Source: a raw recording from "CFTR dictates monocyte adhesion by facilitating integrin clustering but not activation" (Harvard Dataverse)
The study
The authors ask how CFTR, the channel mutated in cystic fibrosis, affects monocyte adhesion and the integrins involved. The collection holds flow-chamber recordings from three experiment days, with or without the chemokine CCL2 and with 0, 10 or 50 µM CFTR inhibitor.

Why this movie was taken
It is one field of many, recorded on 2022-09-15 without CCL2 (inferred from folder and sheet labels) and with 10 µM CFTR inhibitor (compound and timing not recorded). 'Rolling' names the assay, not what each cell does. The monocytes' source is not recorded; the paper describes a chamber coated with P-selectin and ICAM-1. Single-panel transmitted light with DIC-like relief; nothing is fluorescent and integrins are not labelled. Dark bands at top and bottom appear to be the channel walls. Flow runs right to left (inferred from motion); shear stress and time since perfusion began are unknown. 200 frames, 0.3 s apart, 0 to 59.7 s: every third raw frame, fixed contrast, no registration. About 0.97 µm per pixel (inferred). Cell density differs between fields, and one field has no control within it.

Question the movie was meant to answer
How do monocytes treated with CFTR inhibitor, without CCL2, behave on the coated surface under flow?

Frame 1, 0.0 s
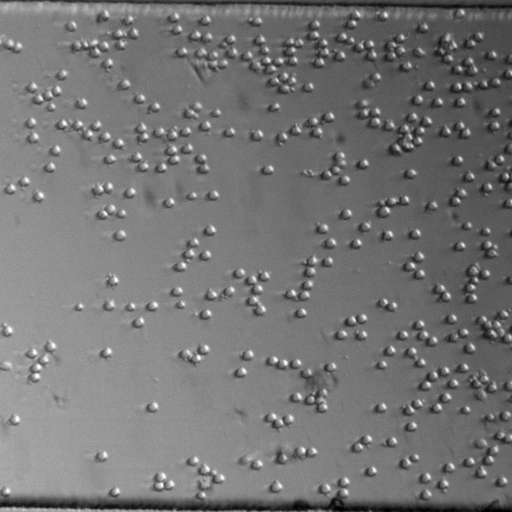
Monocytes have settled at the floor of a flow chamber that stands in for an inflamed vessel wall. In such assays PSGL-1 on the monocyte catches P-selectin through fast, short-lived bonds that let a cell tether and roll. The β2 integrins LFA-1 and Mac-1 can then bind ICAM-1, and once switched to high affinity they hold the cell still against drag. CCL2, acting through CCR2, normally helps drive that switch. It is absent here, so any arrest must rely on selectin bonds, basal integrin activity or activation from another source, such as PSGL-1 signalling or, possibly, reduced CFTR function under the inhibitor.

At the start the surface already carries a few hundred cells, so capture is well under way. They are more crowded toward the upstream end and along one side wall, and many sit in short chains and clusters, perhaps because bound cells help catch passing ones, although clumps could also arrive ready-made. Nearly all are round and sharply outlined, with no obvious spreading or polarised crawling shape; a few blurred cells probably lie above the focal plane. A single frame cannot separate rolling from firm arrest, so the coming displacements must decide.

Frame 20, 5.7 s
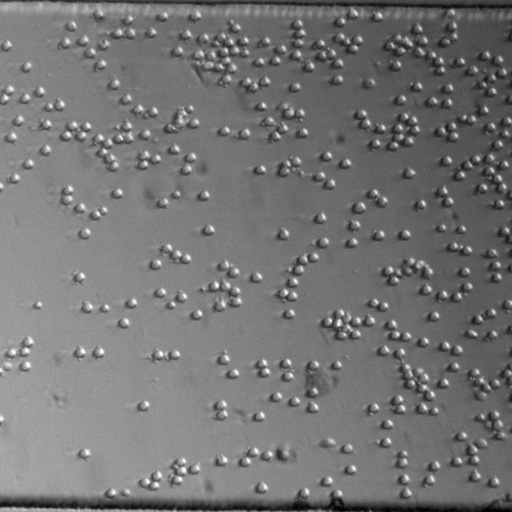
Most of these monocytes are rolling, which the first frame could not show. Most isolated round cells creep downstream at roughly 0.5 to 5 µm/s, typically about 2 µm/s, far slower than cells that sweep past as blurs, so bonds to the surface must be braking them. P-selectin–PSGL-1 bonds that form at the leading side and break at the rear are the likely brake. Neighbours differ widely: a few cells barely move over these 5.7 s, while others shift two or three cell diameters. That spread probably reflects differing bond numbers, with some integrin engagement possible in the slowest, but so short a hold does not prove firm arrest.

Capture also continues. A blurred group sweeps in at about 1.8 s, and by 3 to 4 s a compact cluster sits among cells already rolling there; a second group settles farther upstream by 5.7 s. Bound cells may catch passing ones through leukocyte PSGL-1 and L-selectin, but these arrivals look partly clumped already, so both explanations remain open.

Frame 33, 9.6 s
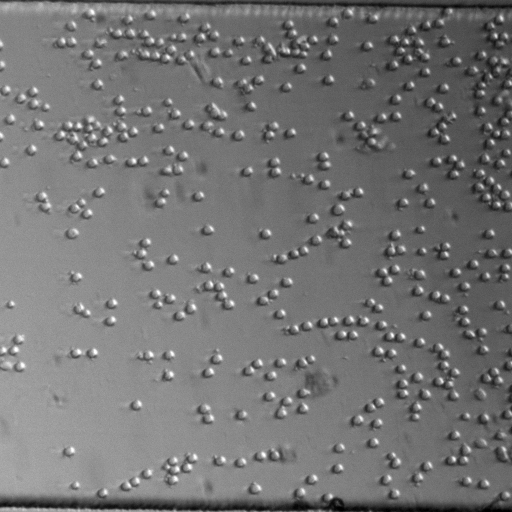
Drag is pulling some monocyte clumps apart while single cells keep rolling. The compact cluster in the mid-upstream part of the field bunches and blurs at its downstream edge by 6.9 s, then stretches into a nearly single-file strand along the flow by 8.4 s. The blur suggests that upper cells tumble over those below and form new bonds with the floor, probably through P-selectin, as weak cell-cell contacts give way. Chains can therefore come from unravelling clumps, a third route alongside the two proposed earlier. In the arched group just upstream, part goes out of focus at 6.9 s and fewer cells remain by 7.8 s, so some probably left the surface or rolled onward. Another clump is blurring at 9.6 s.

Isolated rollers mostly move at about 1 to 5 µm/s, while a few cells hardly shift over these 3.9 s. Those few could be held by basally active integrin or simply by more selectin bonds. No clear spreading accompanies their pause.

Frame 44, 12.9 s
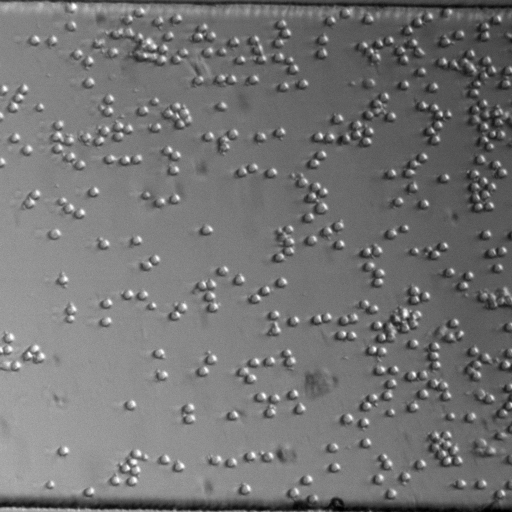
Clumps of monocytes are still arriving, and they move much faster than the single rollers they run into. One clump enters from upstream around 11.4 s, covers roughly 40 µm between 11.7 and 12.3 s as a blur, then about half that in the next 0.6 s as it meets slower rollers, leaving a few cells behind. A stacked clump catches more flow per cell touching the floor, so each bond probably carries more load until more cells make contact. Near the less crowded side wall another clump also brakes, nearly stalling by 12.9 s but staying compact. The clump that was blurring at 9.6 s has come into focus and loosened, consistent with its upper cells reaching the floor.

The single-file chain is opening up: its leading cells advance at about 4 to 5 µm/s, those behind mostly at 1.5 to 3 µm/s, so they roll largely independently. One isolated mid-channel cell advances only about 1.5 µm over 3.3 s, and no spreading is evident; arrest remains unproven.

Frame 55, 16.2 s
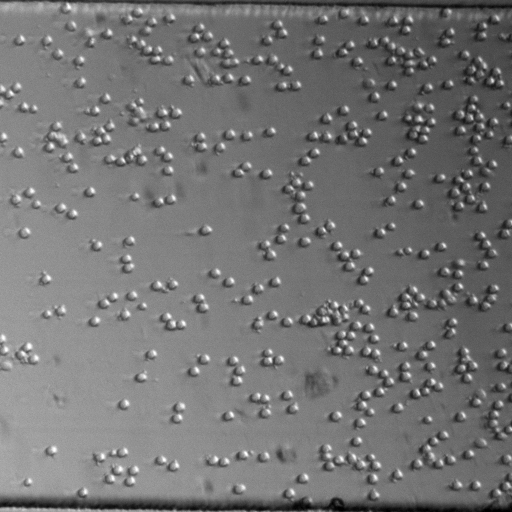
Clumped monocytes lurch downstream while single cells keep a slow roll, so selectin-type braking seems less effective for stacked cells. The mid-upstream clump advances about 65 µm in 3.3 s, near 20 µm/s. It overruns the row of slow rollers ahead, leaves a loose group beside and behind it, and is lower and longer by 16.2 s. Upper cells probably tumble forward, land and form new bonds.

The near-stall at the less crowded side wall was only a pause: that clump blurs by 14.1 s and opens, and much of it probably forms the line about 75 µm downstream. Near the opposite wall, another stack sheds a group that races ahead between 14.1 and 15.0 s and has largely left by 16.2 s. Clump breakup therefore feeds both loss and capture.

Isolated cells mostly roll at 1 to 6 µm/s. One mid-channel cell, probably the one noted before, again moves only about 1 µm; that longer hold makes integrin engagement more plausible, but it stays round and arrest is still unproven.

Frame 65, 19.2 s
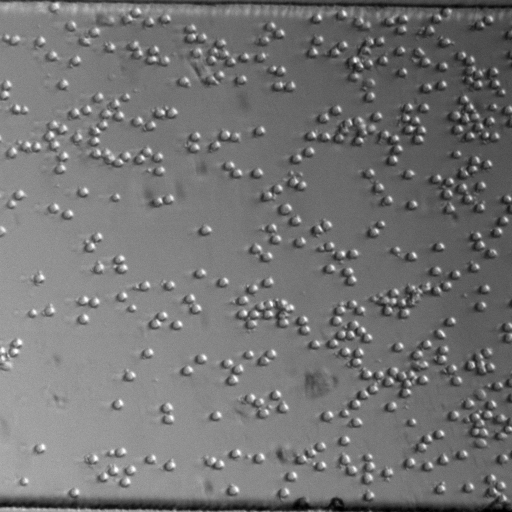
Monocyte clumps move in stop-and-go bursts here, flattening as they go, while single cells roll steadily at mostly 1 to 5 µm/s. The mid-upstream clump sits almost still until 16.8 s, lurches about 25 µm by 17.7 s as its upper cells blur, then nearly stalls until 18.6 s. By 19.2 s it has spread into a lower, looser group. Probably its floor-level P-selectin bonds hold until drag on the stack breaks them, and tumbled cells then form new bonds. Farther upstream, a small stack creeps forward until 18.3 s, then rushes roughly 45 µm in 0.9 s into the back of another clump and piles onto it. Slow rollers thus act as obstacles that gather faster cells.

The isolated mid-channel cell shifts by less than half a micrometre over these 3 s, and several other cells have kept their places to within about 2 µm since the start. Such holding without added CCL2 could reflect β2 integrin on ICAM-1; in neutrophils, P-selectin contact alone activates β2 integrin locally within a second (PMC9692129). The cells remain round, though, other contacts could hold them, and rolling dominates.

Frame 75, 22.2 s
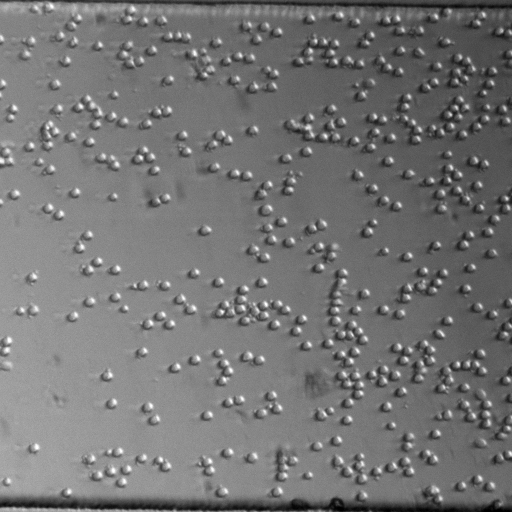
Monocyte clumps keep unstacking into rolling single cells, now spreading across the flow as well as along it. A small group pulls ahead of a mid-upstream clump at about 30 µm/s between 20.1 and 20.7 s, slows to roughly half that as it nears slower rollers, and by 22.2 s seems to have joined them in a line of about six cells across the flow. Fast cells are probably slowing to their neighbours' pace as they regain P-selectin bonds, though contact or altered flow around the slow cells could contribute. In the crowded group nearer the side wall that was fuller at the start, stacked cells bunch from about 19.8 s and many have spread onto the floor by 21.3 s.

Single rollers mostly cover about 1 to 5 µm/s. The stationary mid-channel cell holds its place again, and a few other cells also shift hardly at all. Stable holding is a minority behaviour rather than a single case, plausibly integrin-supported, but none clearly spreads.

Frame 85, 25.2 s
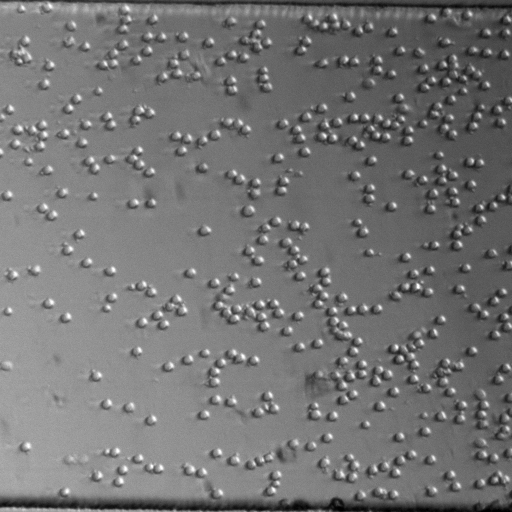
Slow monocytes are acting as brakes for faster ones. Beside the mid-channel cluster, two cells roll at about 6 to 9 µm/s until 23.7 s, then fall to about 2 to 3 µm/s as they line up behind slower rollers. New P-selectin bonds could do this, but direct contact or flow sheltering fits equally well, because the slowing begins at the neighbour. Just beyond them, a blurred clump lurches roughly 15 µm by 22.8 s and unstacks into an oblique line whose leading cells then barely advance while those behind close up. With its neighbours it makes a winding chain across the flow. Farther upstream, a fast streak at 24.3 s seems to run into another slow group, where a cell stays out of focus, probably resting on others.

The stationary mid-channel cell has drifted only about 1 µm over 9 s, and several other scattered cells show no displacement over 3 s. Basal β2 integrin–ICAM-1 binding is plausible, but these cells remain round and are far outnumbered by rollers.

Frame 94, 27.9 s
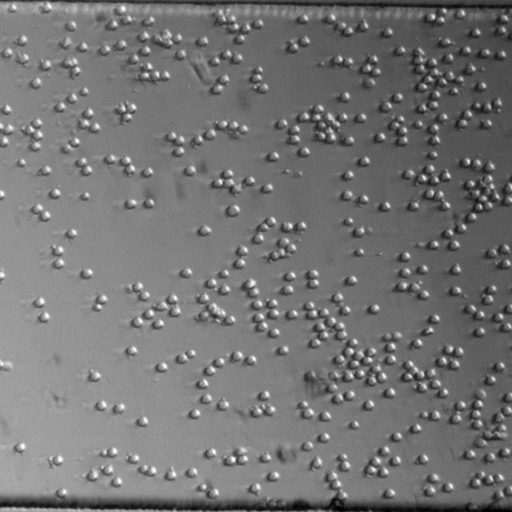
Capture does not need a slow neighbour. A blurred monocyte rides over a small group just upstream of the mid-channel column at 25.8 s. By 26.1 s a cell, probably the same one, has streaked roughly 40-45 µm onto open floor, and it then moves only about 2 µm over the next 1.5 s. Braking that abrupt without a visible neighbour ahead fits new selectin bonds, perhaps P-selectin-PSGL-1, and makes contact or sheltering unnecessary for slowing, though both may still help elsewhere.

Collisions continue too. Toward the less crowded side wall, a clump lurches about 20 µm by 25.8 s, piles onto slower cells at 26.1 s, and by 27.0 s lies mostly as a single compact layer. The mid-channel cluster splits as its downstream cells bunch, stack and pull ahead, while its upstream cells lag. Another clump settles upstream by 27.6 s.

The stationary mid-channel cell has now held to within about 1.5 µm for about 12 s, still round, so basal integrin support remains plausible but unproven.

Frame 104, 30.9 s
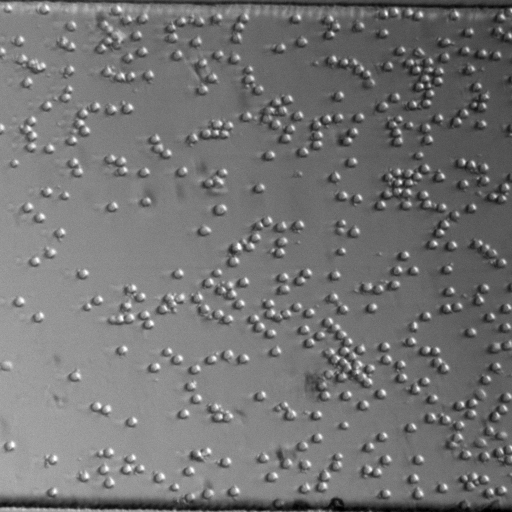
Monocyte groups are cycling between stacking and flattening, and slow rollers help drive both. Upstream of mid-channel, a stacked clump barely moves until 28.5 s, then advances roughly 70 µm by 30.9 s, averaging about 30 µm/s in uneven steps as it runs onto slower rollers. By 30.9 s it lies mostly as one layer, probably with more cells sharing the load through floor-level P-selectin bonds. The reverse happens nearer the less crowded side wall, where an upstream group closes about 20-25 µm between 30.3 and 30.9 s and packs into the back of a cluster, leaving some cells stacked. Toward the opposite wall, part of a dense group pulls free and advances about 15 µm between 29.4 and 30.0 s, leaving an arc of slower cells. A cluster thus does not adhere as a unit.

Isolated rollers cover roughly 0.5-5 µm/s. The stationary mid-channel cell has now held to within about 1.5 µm for about 15 s, and a few other cells also stay put. Lasting adhesion without added CCL2 is increasingly likely for that cell, but its rounded shape does not identify the integrin, if any, that holds it.

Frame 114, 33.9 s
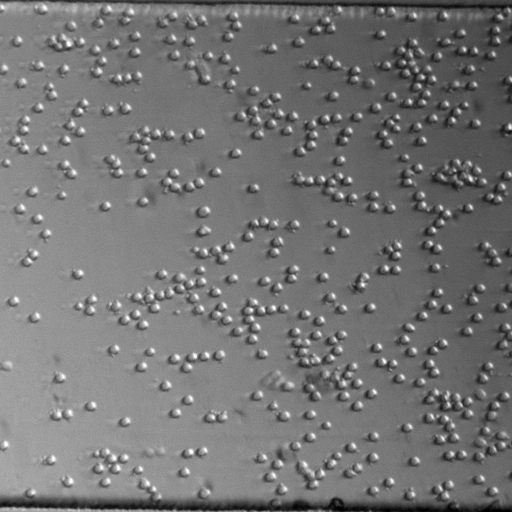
Drag is moving stacked monocytes in alternating slips and holds, probably as floor-level bonds fail under a shared load and re-form; in rolling neutrophils, breakage of a single load-bearing tether already makes the cell jump forward (PMC4928115). The compact mid-upstream clump advances about 25 µm by 31.5 s, leaving a few cells behind, slows to under 10 µm/s until 32.4 s, lurches another 20 µm by 33.0 s and almost stops at 33.3 s. By 33.9 s its leading cells have run ahead and the clump lies as a chain along the flow. Nearer the side wall that was fuller at the start, a downstream group rushes forward as a blur and slows on meeting single cells. Supply continues: a loose group farther upstream becomes a larger, stacked clump between 33.3 and 33.9 s as blurred cells run onto it.

The dense group toward the opposite wall opens into an irregular ring, while out-of-focus cells appear at its downstream edge at 33.9 s, perhaps lifting or tumbling off.

Isolated rollers cover about 0.5-5 µm/s. The stationary mid-channel cell has held to within about 2 µm for about 18 s without spreading, so durable adhesion is well supported, but not the receptor behind it.

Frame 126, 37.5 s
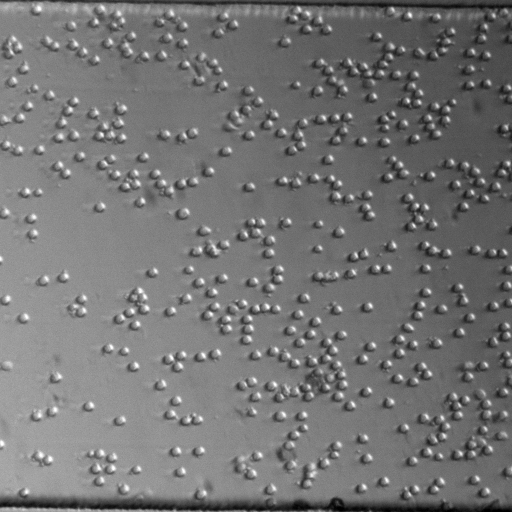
Stacking makes monocyte adhesion fragile: a large pile fails in about a second while nearby single cells keep their slow roll. The bulky clump that had arrived mid-upstream is still piled up at 34.5 s, has shifted roughly 40 µm with its upper cells blurred by 35.1 s, and at 35.4 s is an out-of-focus group moving near 100 µm/s that is gone by 35.7 s. The single cells left behind are largely the slow rollers it had covered, still close to their earlier places. The pile was therefore swept onward rather than flattened, probably as its few overloaded P-selectin bonds gave way together while the cells beneath kept theirs. The mid-channel chain also splits: its leading cells run ahead, while those behind bunch into a small cluster that lingers.

Toward the opposite wall, cells come off the front of the dense group as a low row.

Isolated rollers cover about 0.5-5 µm/s. The stationary mid-channel cell has held for about 21 s while a visibly larger cell beside it rolls some 20 µm. Such close neighbours see similar flow, although the larger cell feels more drag, so the difference probably lies partly in their bonds or the local coating, possibly basal integrin engagement.

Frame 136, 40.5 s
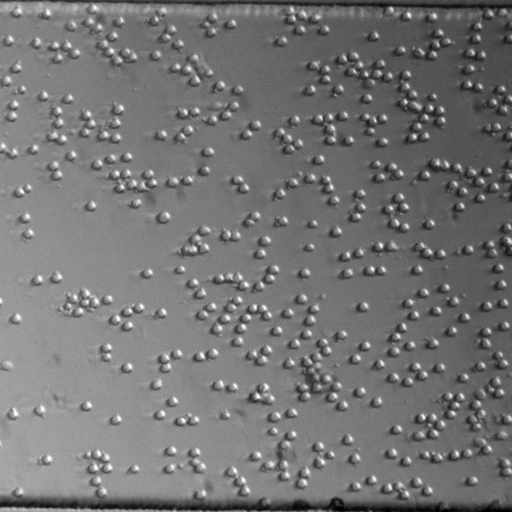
Crowded monocytes need not slip together. In the dense group toward the less crowded side wall, cells lie mostly side by side around an out-of-focus mark that has not moved since the start, and over these 3 s each rolls on at its own 1-5 µm/s, with a few leaving at the downstream edge. Cells in a single layer probably bear their own drag on their own P-selectin bonds, unlike cells carried on top of others. A small stacked row just upstream of mid-channel does slip: it blurs at 37.8 s, rushes about 35 µm by 38.1 s and leaves one cell behind. It meets slow rollers by 38.4 s, and by 40.5 s its probable members lie in an arc with them, rolling at roughly their pace. Farther downstream, a stack leaves the slow cells beneath and beside it, lurches mostly between 39.0 and 39.6 s, and joins a smaller cluster.

Isolated cells mostly roll at about 0.5-5 µm/s. The stationary mid-channel cell has now held for about 24 s, even as a small clump slides alongside it. That supports strong adhesion, plausibly basal integrin binding, but the receptor remains unidentified.

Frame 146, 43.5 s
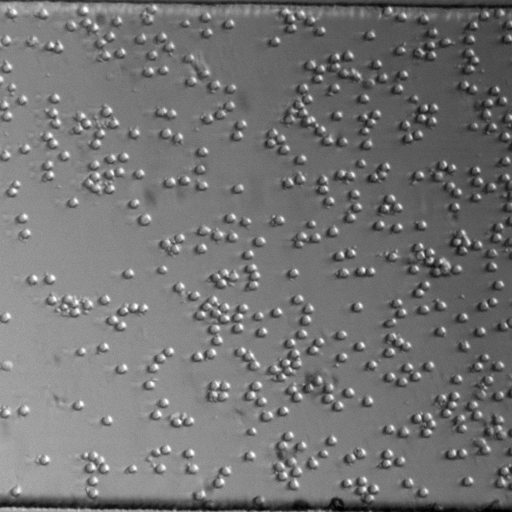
Slow monocytes again stop faster clumps, but the captured cells can stay piled up. A blurred group enters upstream of mid-channel at 42.0 s, runs into a row of slow rollers, and by 42.6 s sits packed behind and on top of them, with almost no advance through 43.5 s. The obstacle, shared P-selectin bonds or both could hold the pile.

Layers also separate. In a small stack toward the less crowded side wall, the lower cells stay nearly in place while upper ones slip roughly 25-30 µm between 41.4 and 42.3 s and settle beside a slow pair, making a four-cell patch. Cell-cell contact gave way before floor bonds did.

Isolated cells mostly roll at about 0.5-6 µm/s. Roughly a fifth of them shift 3 µm or less in 3 s, most of these still creeping and only a few truly still; all remain round, so integrin involvement is unresolved.

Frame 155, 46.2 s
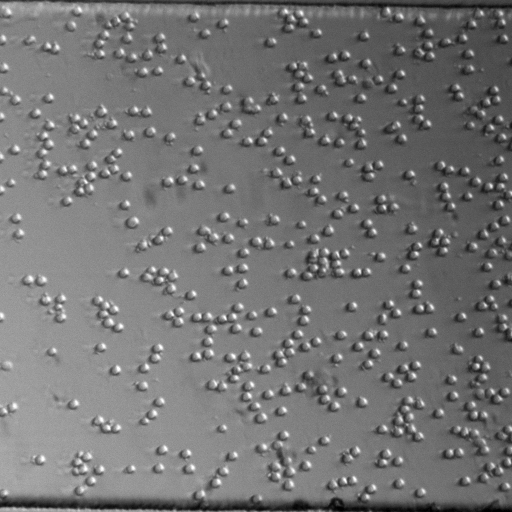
Capture by slow neighbours was temporary: the monocyte pile that had packed behind slow rollers upstream of mid-channel breaks loose. Its upper cells blur at 43.8 s, and by 44.4 s the group has shifted about 35-40 µm and lies as a longer, lower band. It nearly stalls and re-stacks on reaching a few slow cells, holds compact through 45.6 s, then lurches another 25-30 µm by 46.2 s. A pair it reached has crept only about 5 µm and now sits at its rear, so slow rollers delay a clump without anchoring it. Load on the floor-level P-selectin bonds probably builds with stacking until they fail together.

Nearer mid-field, another clump runs about 50 µm between 44.4 and 45.3 s, then slows among single cells. The most downstream clump loosens to fewer cells, so some probably washed onward.

Isolated cells mostly roll at about 0.5-4 µm/s. A few round cells, including the one mid-channel, hardly shift, so firm adhesion remains a minority behaviour, its receptor unidentified.

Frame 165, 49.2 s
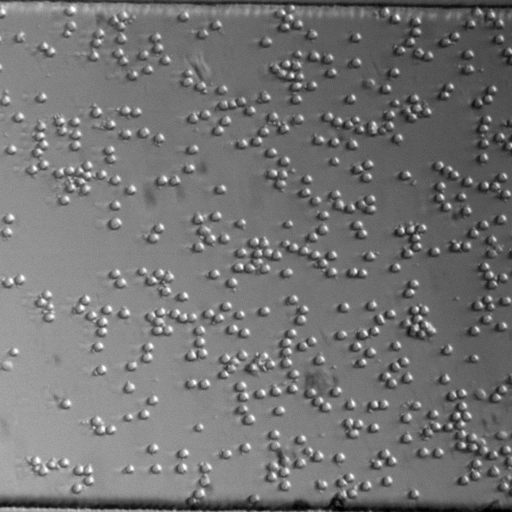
Monocyte stacks keep failing all at once, but detached cells can be recaptured farther along. At the upstream end, a small stack holds through 48.0 s and is gone by 48.3 s, leaving about one cell in its place. A blurred group, possibly the same cells, is by then about 170 µm downstream on the same path, and by 48.6 s it is piled among slow rollers. Such a speed, above 500 µm/s if these are the same cells, implies almost no bonds in transit, so braking probably reflects new P-selectin bonds, contact with neighbours, or both.

A second arriving clump packs behind slow cells from about 47.1 s, blurs at 48.6 s, then lurches roughly 60 µm onto a slow pair, leaving a few cells behind. The pile followed last time advances another 45 µm or so by 47.7 s, then flattens and almost stalls.

Isolated cells mostly roll at 0.5-5 µm/s. A mid-channel cell and two near a side wall hardly shift while staying round, so integrin support remains possible but unproven.

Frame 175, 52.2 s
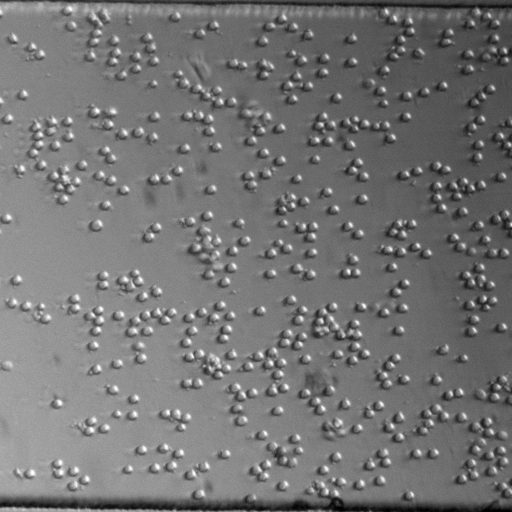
A flattened monocyte group can become fragile again. The mid-channel group that had spread and nearly stalled sits almost still as a layer until 49.8 s. Blurred cells then run onto its upstream side at 50.1 s, it is densely packed by 50.7 s, and its cells blur as it slides roughly 40-45 µm by 52.2 s, leaving a few behind. Added cells probably raised the drag on P-selectin bonds that had held the layer, so braking by flattening is reversible.

A stack upstream holds to 49.8 s, jumps about 20 µm in 0.3 s, pauses against slow rollers, then passes them at about 25-50 µm/s and leaves several behind. In the recently recaptured pile, upper cells slip some 25 µm by 49.8 s, leaving a floor-level row; the front stays stacked yet creeps at only about 5 µm/s, so stacking alone does not ensure release.

Isolated cells mostly roll at about 0.5-6 µm/s. A few round cells hardly shift, their receptor still unidentified.

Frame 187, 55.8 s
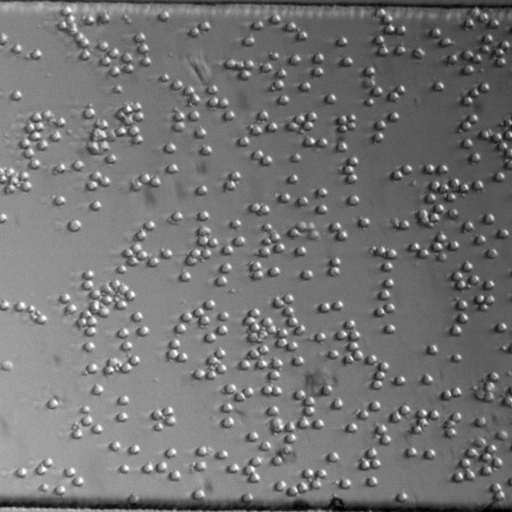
Differences in rolling speed among the monocytes build new piles even within a group that had just unstacked. By 52.8 s the mid-channel group's upper cells have slipped off downstream, leaving slower cells behind. The leaders then creep only about 5 µm until 54.0 s, with open floor ahead, so new bonds, probably P-selectin-PSGL-1, are the likelier brake than contact. Followers close in and stack by 54.6 s; by 55.8 s the cells lie mostly in one layer again.

Collisions also enlarge groups. Nearer one side wall, a clump covers more than 100 µm, pauses around 53.4-54.0 s, then runs into slow rollers and ends as two piles. On the other side of mid-channel, cells run into a small group that becomes a dense cluster. The slow-creeping pile noted last time sheds its front: a few cells jump about 60 µm between 53.1 and 54.0 s and stop, while most of the rest barely moves.

Isolated cells mostly roll at 0.5-4 µm/s. Several cells stay put without spreading, but one near the initially crowded wall, unmoved since the start, rolls off at about 55.2 s. Its 55 s hold was reversible, which even an integrin bond can be, so the receptor stays unresolved.

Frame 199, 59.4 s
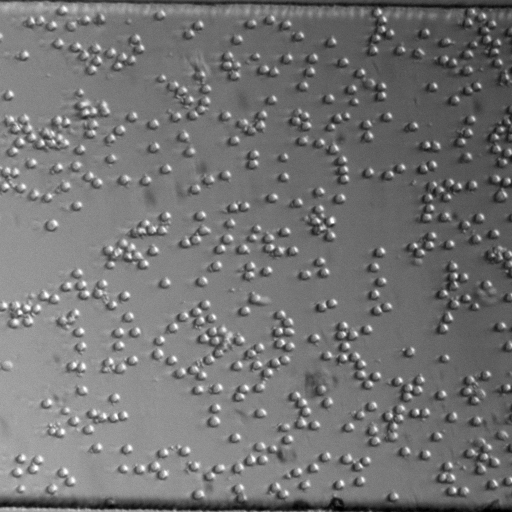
Speed mismatches between monocytes still drive the cycle of piling up and release as the recording ends. Upstream of mid-channel, a stack lets go after 56.4 s, covers about 45-50 µm in 0.6 s, then slows to roughly 10 µm/s or less from 57.6 s as it meets slow rollers, where it sits as a compact cluster. The dense cluster nearer one side wall creeps until 57.0 s, lurches some 25 µm by 58.2 s and then barely advances, with out-of-focus cells at its upstream end at 59.4 s. Farther downstream, another group splits: its front rushes ahead while a few cells lag behind. P-selectin bonds breaking under shared load and re-forming would explain these slips and holds.

Isolated cells mostly roll at 0.5-5 µm/s. Several round cells shift by 2 µm or less over 3.6 s, possibly with basal β2 integrin support, while the cell that let go near the wall keeps rolling slowly. Across the minute, then, rolling dominates and stable holding is a minority behaviour without obvious spreading: only about 10 cells, some 3%, keep their place to within 4 µm over 20 s. Without a control in this field, neither can be attributed to CFTR inhibition.

